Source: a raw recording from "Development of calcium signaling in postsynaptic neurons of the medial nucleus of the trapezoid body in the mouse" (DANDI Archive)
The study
The MNTB is an auditory brainstem relay of glycinergic neurons, each driven by a giant glutamatergic synapse, the calyx of Held. The authors imaged calcium in slices from mice aged one day to three weeks, spanning hearing onset (about day 12), while giving transmitter receptor agonists or trains of electrical stimuli.

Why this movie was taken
It is one of many recordings made to compare calcium signalling across ages and stimuli; nobody chose it for what it shows, and it may be uneventful. Male mouse, postnatal day 7, electrical stimulation at 100 Hz; stimulation times are not stored. Widefield GCaMP fluorescence (brighter when calcium rises). Left: fluorescence at fixed contrast, not corrected for bleaching. Right: dF/F against each pixel's running 40 s median after removing a linear trend (dark grey none, black -2.4%, white +7.1%), so slow or sustained changes are suppressed. Paired light and dark edges there suggest movement; bands or uniform shifts may be optical. Motion is not corrected. Every second frame of raw frames 31-223 of 240 is shown, about 2 s apart, 0 to 192.2 s of clip time; pixels binned 4x4. Spatial scale not recorded; view may be rotated or mirrored.

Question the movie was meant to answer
Does calcium in MNTB cells change during 100 Hz stimulation at this age, and if so when, where and in which cells?

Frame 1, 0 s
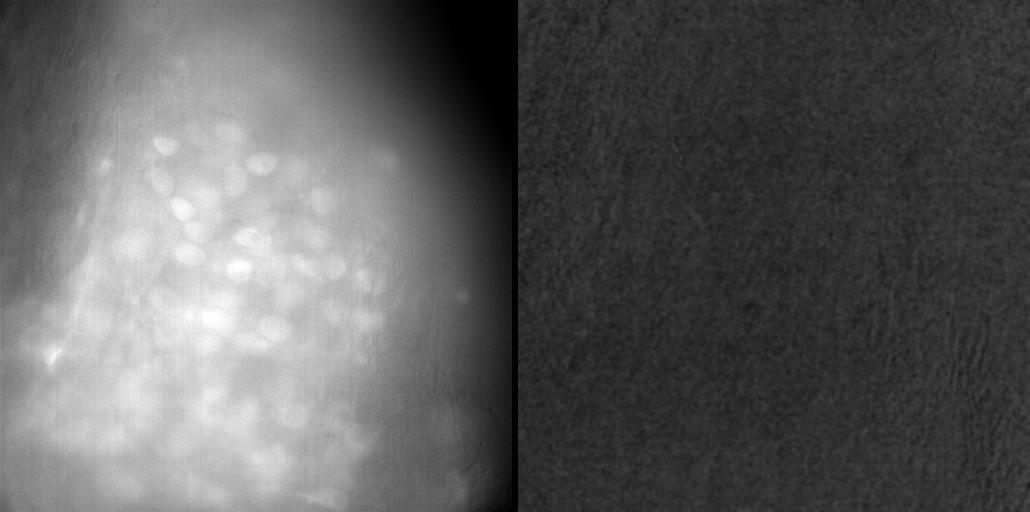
The principal neurons of the MNTB lie here as a cluster of rounded to oval cell bodies, the compact globular shape typical of this nucleus, flanked by dimmer, streaked tissue that is probably fibre tract. Each neuron normally receives one dominant calyx of Held, which releases glutamate onto its soma. From other work, AMPA and NMDA receptors depolarise the cell, and calcium enters through NMDA receptors and voltage-gated channels, perhaps with release from stores; pumps, exchangers and buffers then clear it. At postnatal day 7, before hearing onset, calyces are still maturing, NMDA currents are large and calcium buffering is changing. GABA and glycine inputs may also be depolarising or only weakly inhibitory at about this age. A 100 Hz train therefore asks whether rapid, repeated input outpaces clearance, and whether all neurons respond or only those whose axons were recruited and survived slicing.

For now the nucleus appears quiet: no soma stands out in dF/F, which is near zero throughout. Somata differ in resting GCaMP brightness, but this could reflect expression, depth or health as easily as calcium. Several show a slightly dimmer centre, consistent with indicator kept out of the nucleus, while blurred cells lie deeper, adding out-of-focus haze that would dilute any response.

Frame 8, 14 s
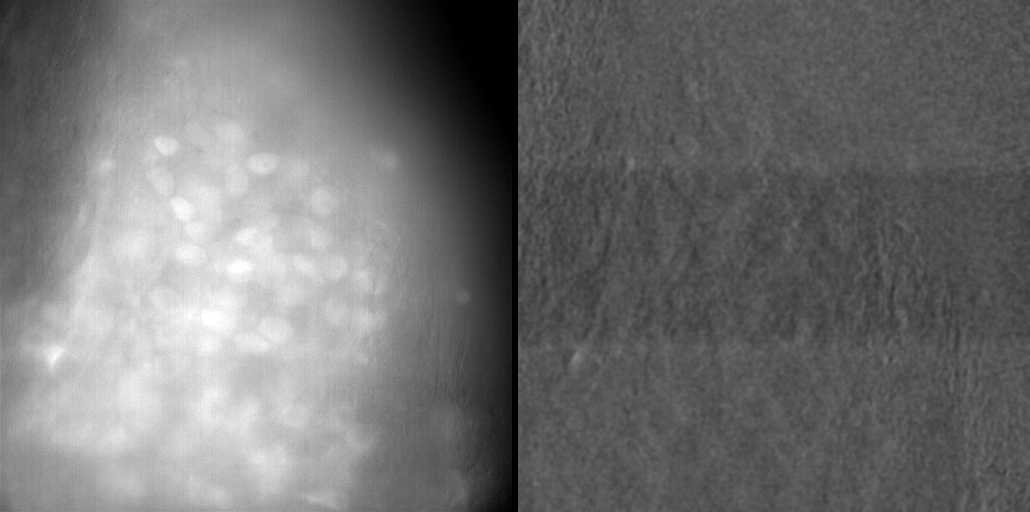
The principal neurons stay at their resting calcium level: no soma brightens as a whole, as it should if a train drove glutamate receptors and calcium channels hard enough to fill the cytoplasm. Such a quiet baseline is plausible, because before hearing onset MNTB activity in vivo comes in bursts generated by the cochlea, and slicing removes that drive. Either stimulation has not begun or it raises calcium too little or too briefly to register at 2 s sampling.

What does change is the tissue's position. From about 10 to 14 s, fine light and dark edges build up along the fibre tracts, soma borders and the bright process at the nucleus margin, while the cells themselves shift slightly together. That fits a small drift of the slice, probably from perfusion or mechanical relaxation, rather than calcium in axons. The straight-edged bands cross cells and fibres alike and reverse between frames, so they are optical.

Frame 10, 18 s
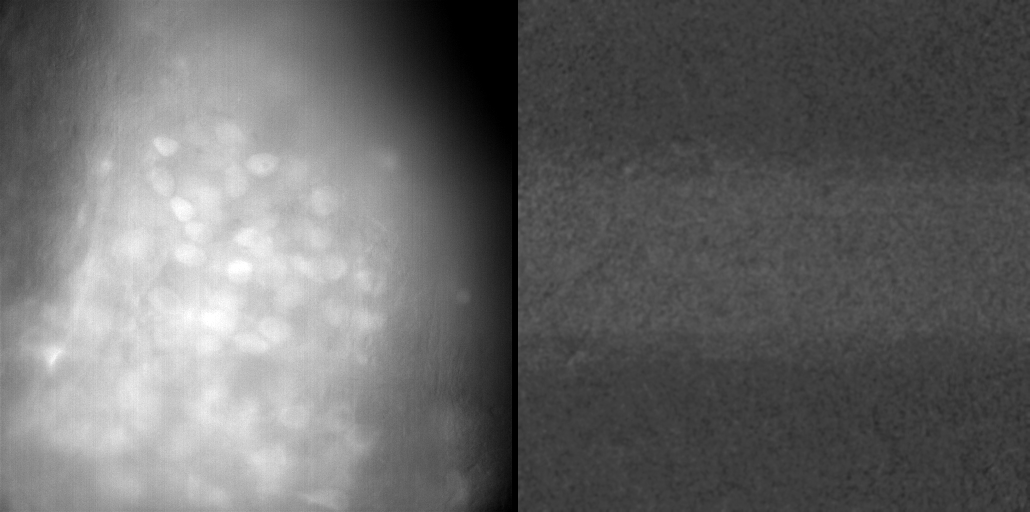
The principal neurons still show no calcium response. At 16 s dF/F jumps several percent, but the rise grows smoothly towards two opposite edges of the field, covers fibre tract and nearly cell-free tissue as strongly as the nucleus, and is gone by 18 s. Calcium entering through glutamate receptors or voltage-gated channels would outline individual somata, and a synaptic volley would follow the calyces rather than straight bands. This is therefore a brief change in illumination or camera timing; whether it coincides with a stimulus cannot be told. The central band, which holds many of the sharpest somata, escapes the flash, and no cell there brightens. A small response in cells under the flash could be hidden at 16 s, but none persists at 18 s.

The light and dark edges along fibres and soma borders have largely faded, with a trace left at the bright marginal process, so the slice has probably settled near its usual position. Their fading supports drift over axonal calcium.

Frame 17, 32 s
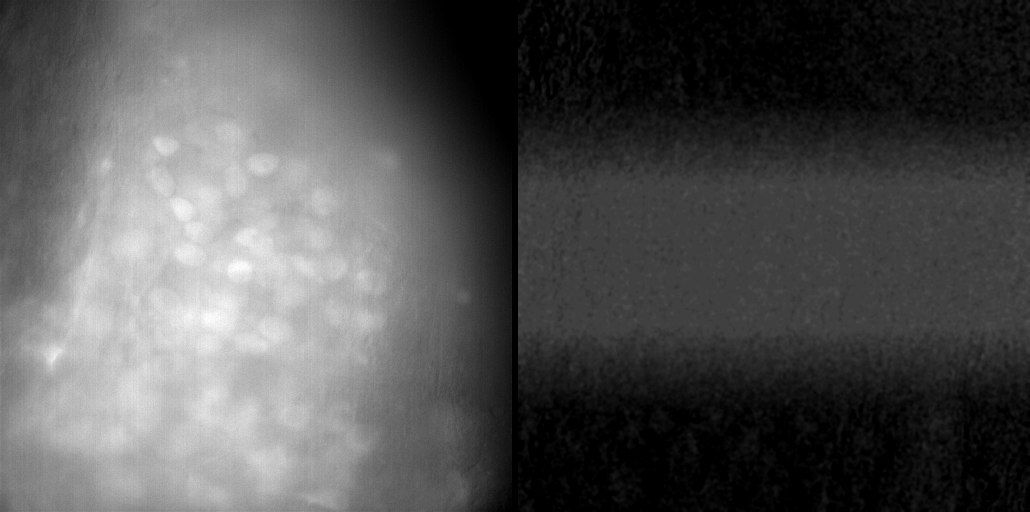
The principal neurons remain at rest: no soma in the evenly lit centre of the nucleus brightens or dims relative to its neighbours between 18 and 32 s. That central strip is at its steadiest from 28 to 32 s, so a train that loaded these cells with calcium should stand out as bright, cell-shaped patches, because GCaMP usually outlasts the calcium rise by a second or more. Either no train has been delivered, or their calyx axons were not recruited, or entry was small enough for buffers and pumps to contain it.

Away from the centre, the signal brightens at 30 s and falls below the scale at 32 s, equally over somata, fibres and nearly cell-free tissue. Calcium cannot swing that way in unison, so this is illumination or camera timing. Its recurrence makes the 16 s flash less likely to mark a stimulus, and cells there could hide a small response. Faint edges on somata and fibres at 20–22 s suggest the slice still shifts slightly.

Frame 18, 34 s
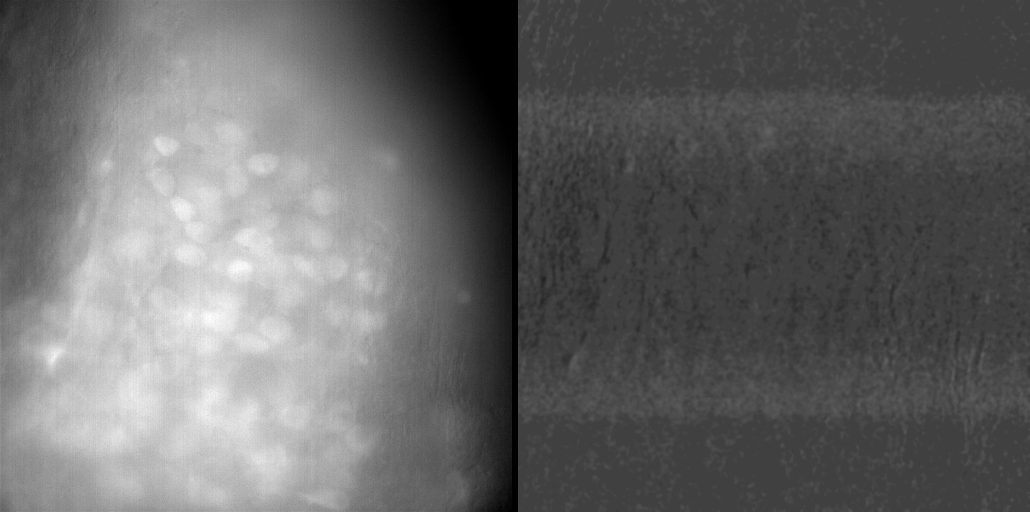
The principal neurons still hold their calcium steady. As the outer parts of the nucleus recover from the one-frame dimming at 32 s, their somata return to near-zero dF/F together with the fibres and cell-poor tissue, and no cell stays brighter than its neighbours. GCaMP would normally keep a strongly loaded soma bright for a second or more, so a large calcium load just before this frame is unlikely. A brief or weak one in the outer cells could have been hidden at 32 s. The faint brighter strips left on either side of the centre cross cells and fibres alike, so they are optical.

The slice has shifted again: thin dark lines, some paired with light ones, reappear along the fibre tract and the bright marginal process. An axonal volley should brighten fibres rather than darken one side of them, so small tissue movement, perhaps from perfusion, explains this better than calcium in calyx axons.

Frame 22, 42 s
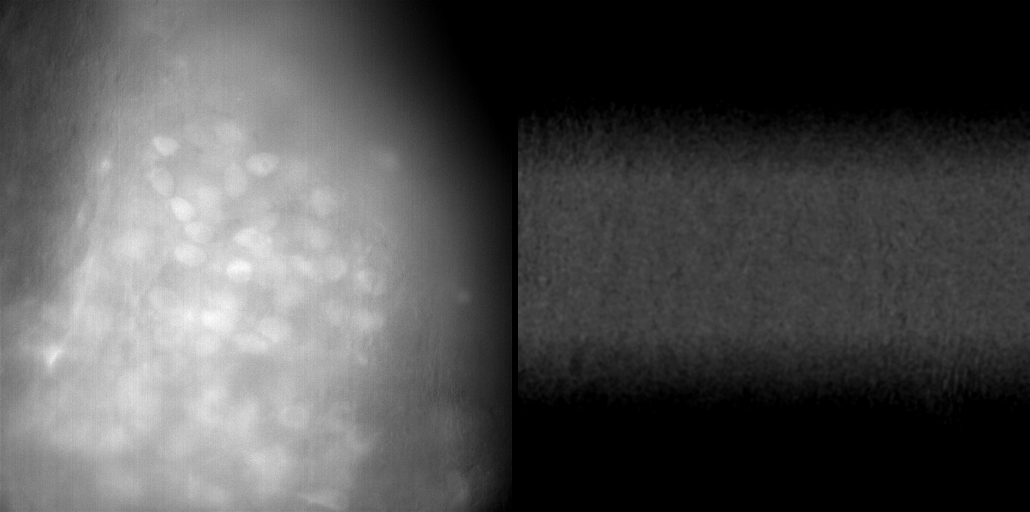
The principal neurons remain at resting calcium, with neither a shared response nor an isolated transient in a single cell. Through the evenly lit centre of the nucleus, dF/F stays featureless from 36 to 42 s, and the sharp somata there cannot be told from the tissue between them. Recruitment of even a few calyces should have picked out individual cells, so these neurons were probably not strongly driven. Weak entry cleared between frames, or diluted by haze from deeper cells, remains possible.

The outer nucleus brightens at 36–38 s, evens out by 40 s and falls below the scale at 42 s, with fibres and cell-poor tissue changing alike. This is again optical, and it leaves the outer somata unreadable at 42 s.

The dark lines along the fibre tract and marginal process have mostly gone by 36 s, leaving only faint traces later. Such quick reversal fits a small, recoverable slice movement better than calcium in axons.

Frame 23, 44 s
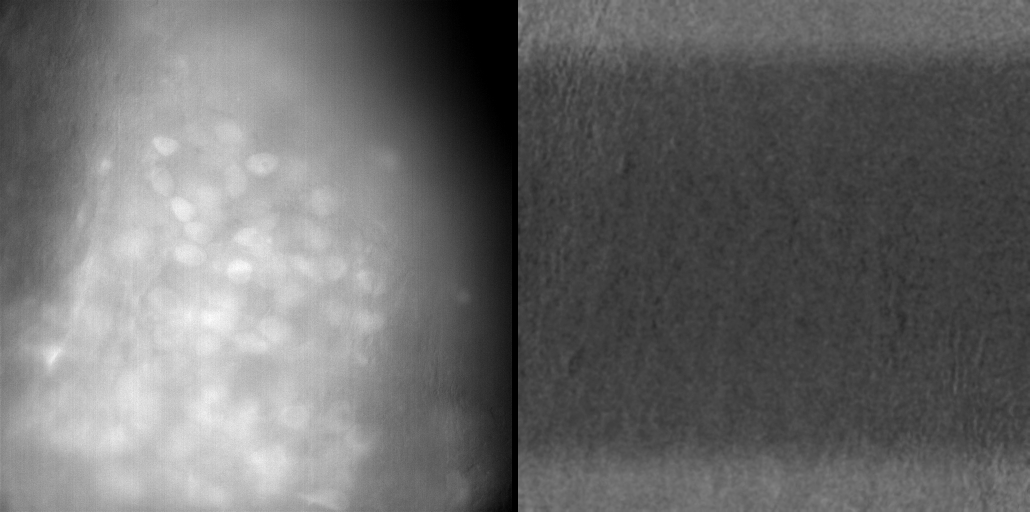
The principal neurons show no calcium change across this interval. As the outer nucleus emerges from the one-frame dimming at 42 s, most somata hidden there can be read again, and they match the fibres and cell-poor tissue around them, with none left brighter. A strong calcium load during the dim frame should still have shown in GCaMP now, because a neuron has to pump and buffer the calcium away before the indicator dims. A large response hidden at 42 s is therefore unlikely in those cells, though a small or quickly cleared one is not excluded. The sharp somata in the centre also remain indistinguishable from the tissue between them.

Only cells at the two outermost margins stay hard to judge, under an optical brightening that spans cells and fibres alike. Fine streaks along the fibre tract and the opposite side of the nucleus are slightly clearer, more consistent with slight slice movement than with calcium in calyx axons.

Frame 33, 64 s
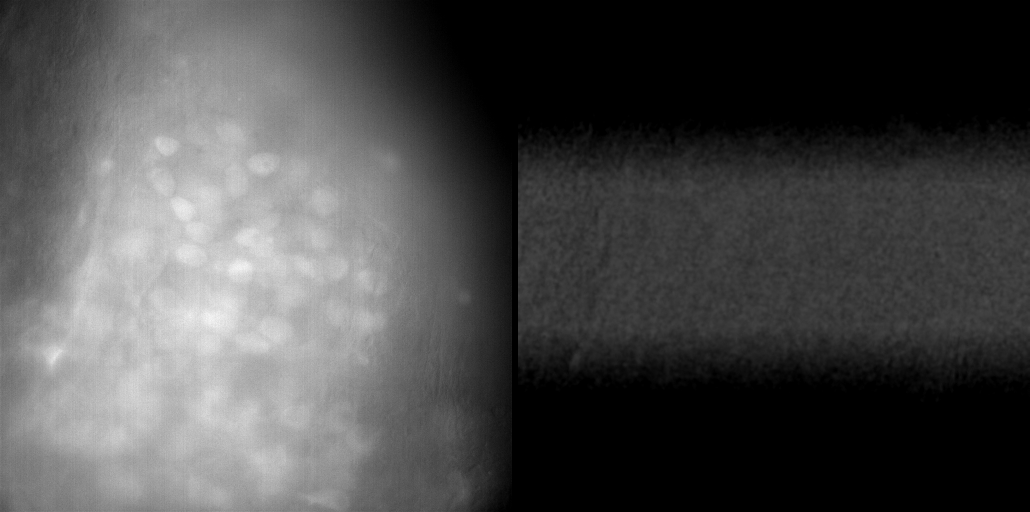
The principal neurons remain at rest, and at 50 s and again from 54 to 60 s this can be judged across almost the whole nucleus, because illumination is nearly even. The exception is 52 s, when the outermost cells dim to the bottom of the scale for one frame together with fibres and cell-poor tissue. No soma, sharp or blurred, rises above its surroundings, so the silence now extends to outer cells that earlier flicker had obscured. There is neither a shared response, as expected if a train recruited many calyces, nor scattered single-cell transients from spontaneous firing large enough to detect. A slow calcium rise would be suppressed in dF/F, but the raw fluorescence shows no obvious gain of somata over neighbouring tissue either.

At 64 s the outer nucleus falls below the scale, more widely than at 42 s, with cells, fibres and cell-poor tissue dimming together. This is optical, not calcium clearance, and it hides those somata; the central neurons stay unchanged. Faint edges along the fibre tract and marginal process at 58–64 s again suggest slight slice movement.

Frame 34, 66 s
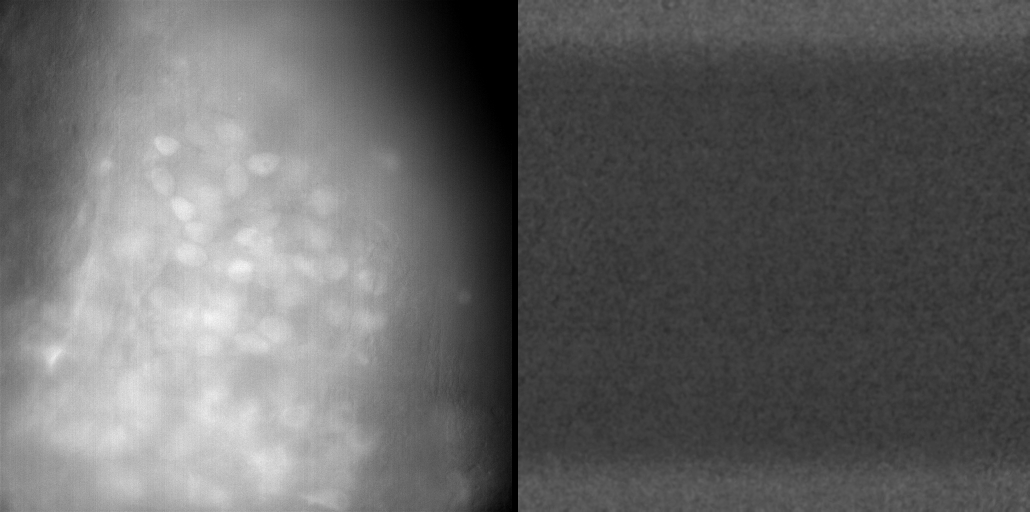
The principal neurons remain at resting calcium. With the widespread dimming of 64 s gone, nearly every soma in the nucleus can be read again, and dF/F is flat across cells, fibres and the tissue between them. A neuron heavily loaded with calcium during the dim frame would probably still be extruding and buffering it, leaving a cell-shaped afterglow in GCaMP, yet none is visible. A small or rapidly cleared rise in the outer cells could still have been missed. The central somata were readable in both frames and stayed quiet, so any train delivered here did not drive them detectably.

The complete one-step recovery, equal in somata and cell-poor tissue, confirms that the dimming was optical, as is the mild brightening left at two opposite margins. The faint edges along the fibre tract and marginal process have also faded, which suggests the slice has settled back rather than that calyx axons have stopped firing.

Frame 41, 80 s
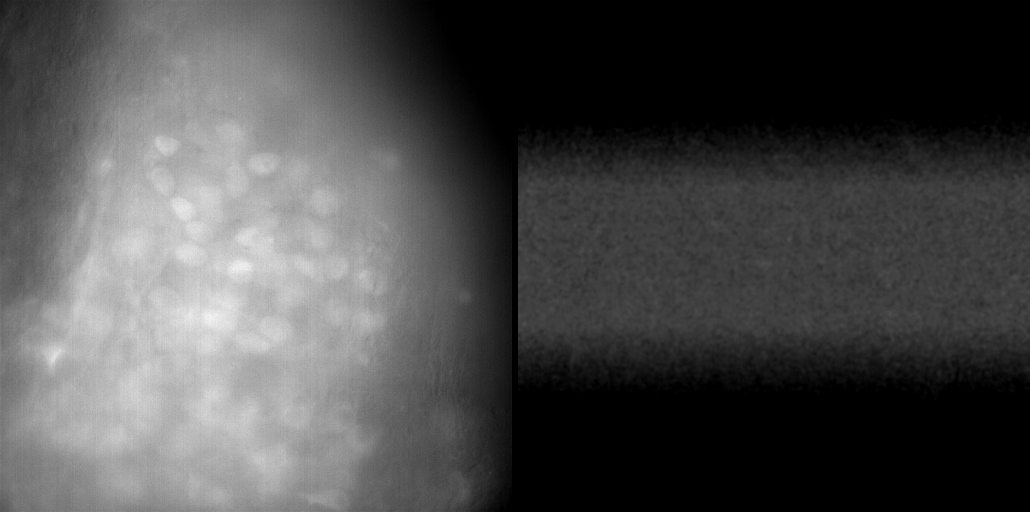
The principal neurons stay at resting calcium through another 14 s. At 78 s almost the whole nucleus is evenly lit, and sharp and blurred somata alike match the fibres and the tissue between them, so no sizeable load was lingering in these cells. If calyces had been firing at 100 Hz shortly before, closely spaced calcium entry should have summed in the somata and left them bright. Either no train has come, or it did not engage these neurons detectably.

At 80 s the outer nucleus goes dark about as extensively as at 64 s, with somata, fibres and cell-poor tissue falling together within one frame. This is optical, and it hides even some of the sharp cells outside the central strip. Those inside the strip remain quiet.

From 68 to 72 s, paired light and dark edges return along the fibre tract and at the bright marginal process, then largely fade by 76–78 s. This is another small, reversible slice shift rather than a volley in calyx axons.

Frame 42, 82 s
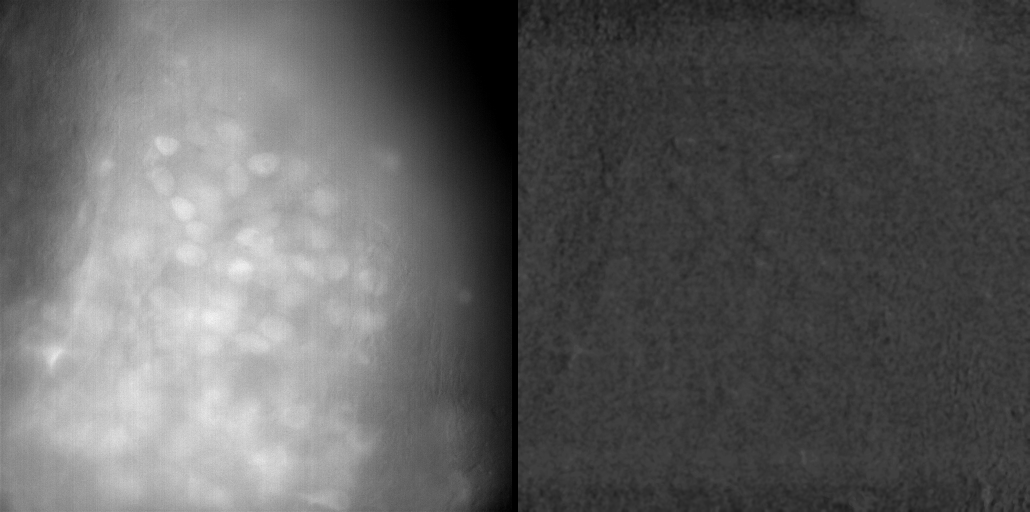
The principal neurons come out of the one-frame dimming at resting calcium. Nearly all the somata hidden at 80 s can be read again, and none carries the cell-wide brightening that a strong, recent calcium load would probably have left in GCaMP. A small or quickly cleared rise in the outer cells could still have been missed.

A few of the brightest, sharpest somata do show very faint light patches in dF/F, as slivers toward one edge of each cell rather than filled cell bodies. In the clearest of them the raw fluorescence does not rise against the surrounding tissue: it stays within about 0.1% of its level over the preceding 20 s. The sliver therefore reflects the running baseline, not calcium entering beneath a calyx, and the others probably do too. Dark streaks nearby along the fibre tract suggest that the slice is also shifting very slightly.

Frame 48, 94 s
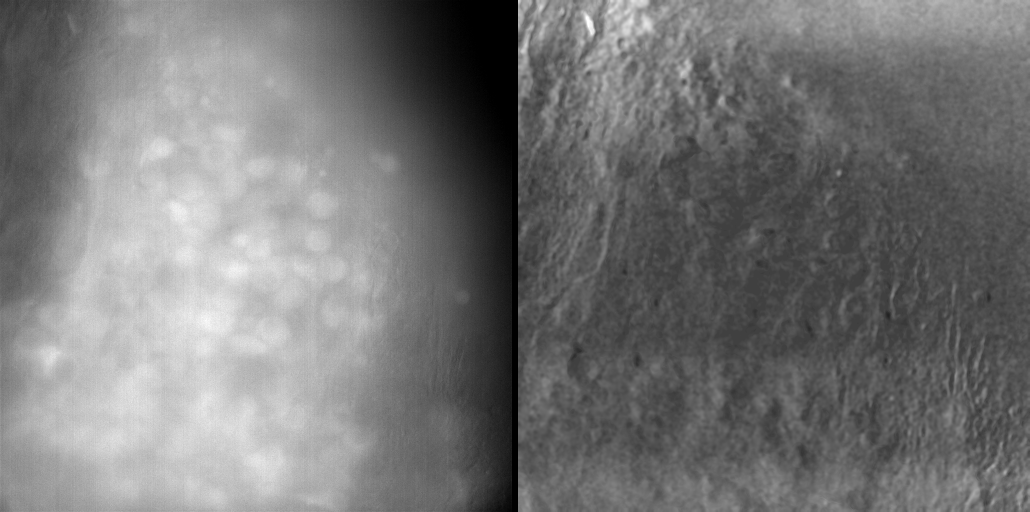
The whole slice changes abruptly here, and this is the likeliest moment for the train. Until 90 s the principal neurons stay at rest. Between 90 and 96 s they move together by roughly a sixth of a soma diameter, most of it by 94 s, and several sharp cell bodies blur while other cells and small bright spots become clearer. Neurons cannot rearrange this way in 2–4 s, so the tissue has shifted sideways and in depth.

Raw fluorescence steps up at the same time, by about 2% over the nucleus and 3% over the fibre tract at 94 s, with a smaller rise in cell-poor tissue. Two other P7 recordings of 100 Hz stimulation from this study also brighten from 92 s, one of them with filled somata and a brief tissue shift. Stimulation here therefore probably fell at about 90–92 s, though the file does not record it.

No soma fills above the general rise. Part of that rise could be calcium in neuropil or deep, blurred cells, which would spread light over the field, but the change of focus could produce it too. The almost featureless centre in dF/F at 92 s is no evidence of quiet, because pixels at their own running median show nothing.

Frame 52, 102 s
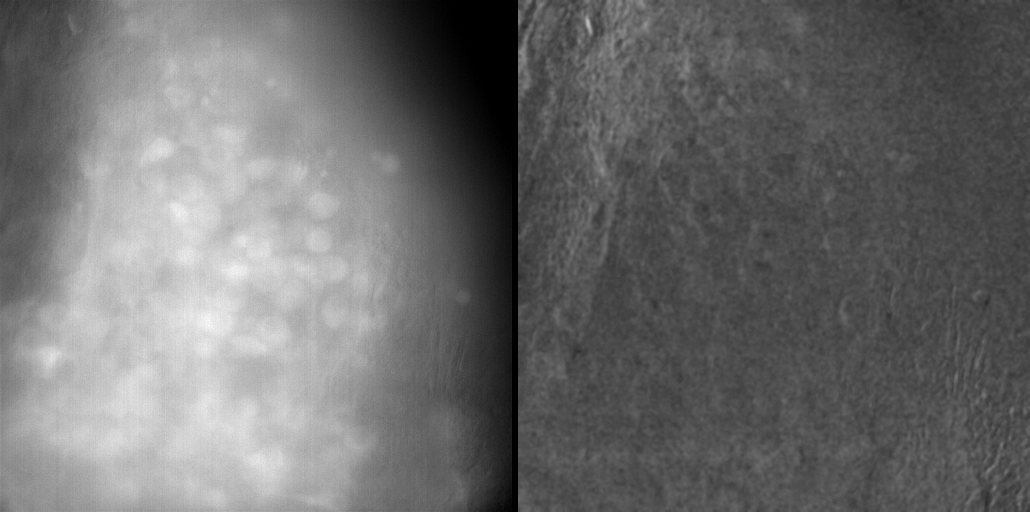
The principal neurons show no identifiable soma response as the slice settles after its shift, just when a response to a train at about 92 s should be visible. From 94 to 98 s many somata carry a light crescent on one side, some with a dark crescent opposite. These face the same way in neighbouring cells, as they would if the tissue moved together, whereas calcium entering a compact soma should fill it within one frame. With the cells realigned, no soma shows a transient above its surroundings, larger than about 0.15% of the signal. The same comparison picks out individual responding somata in another P7 recording of 100 Hz stimulation. One or two isolated somata at the margin look more nearly filled at 98–100 s, but they keep a dark edge, so focus is the likelier cause.

Raw fluorescence remains nearly 2% above its level before the shift at 102 s, in cells, fibres and cell-poor tissue alike, although dF/F over the nucleus is almost flat. Individual somata have gained or lost about 1% relative to their surroundings, in both directions, as a lasting focus change would produce. A sustained or diffuse calcium rise shared with the neuropil cannot be excluded. Streaks persist along the fibres on both flanks, weaker than before, suggesting residual drift rather than continued firing of calyx axons.

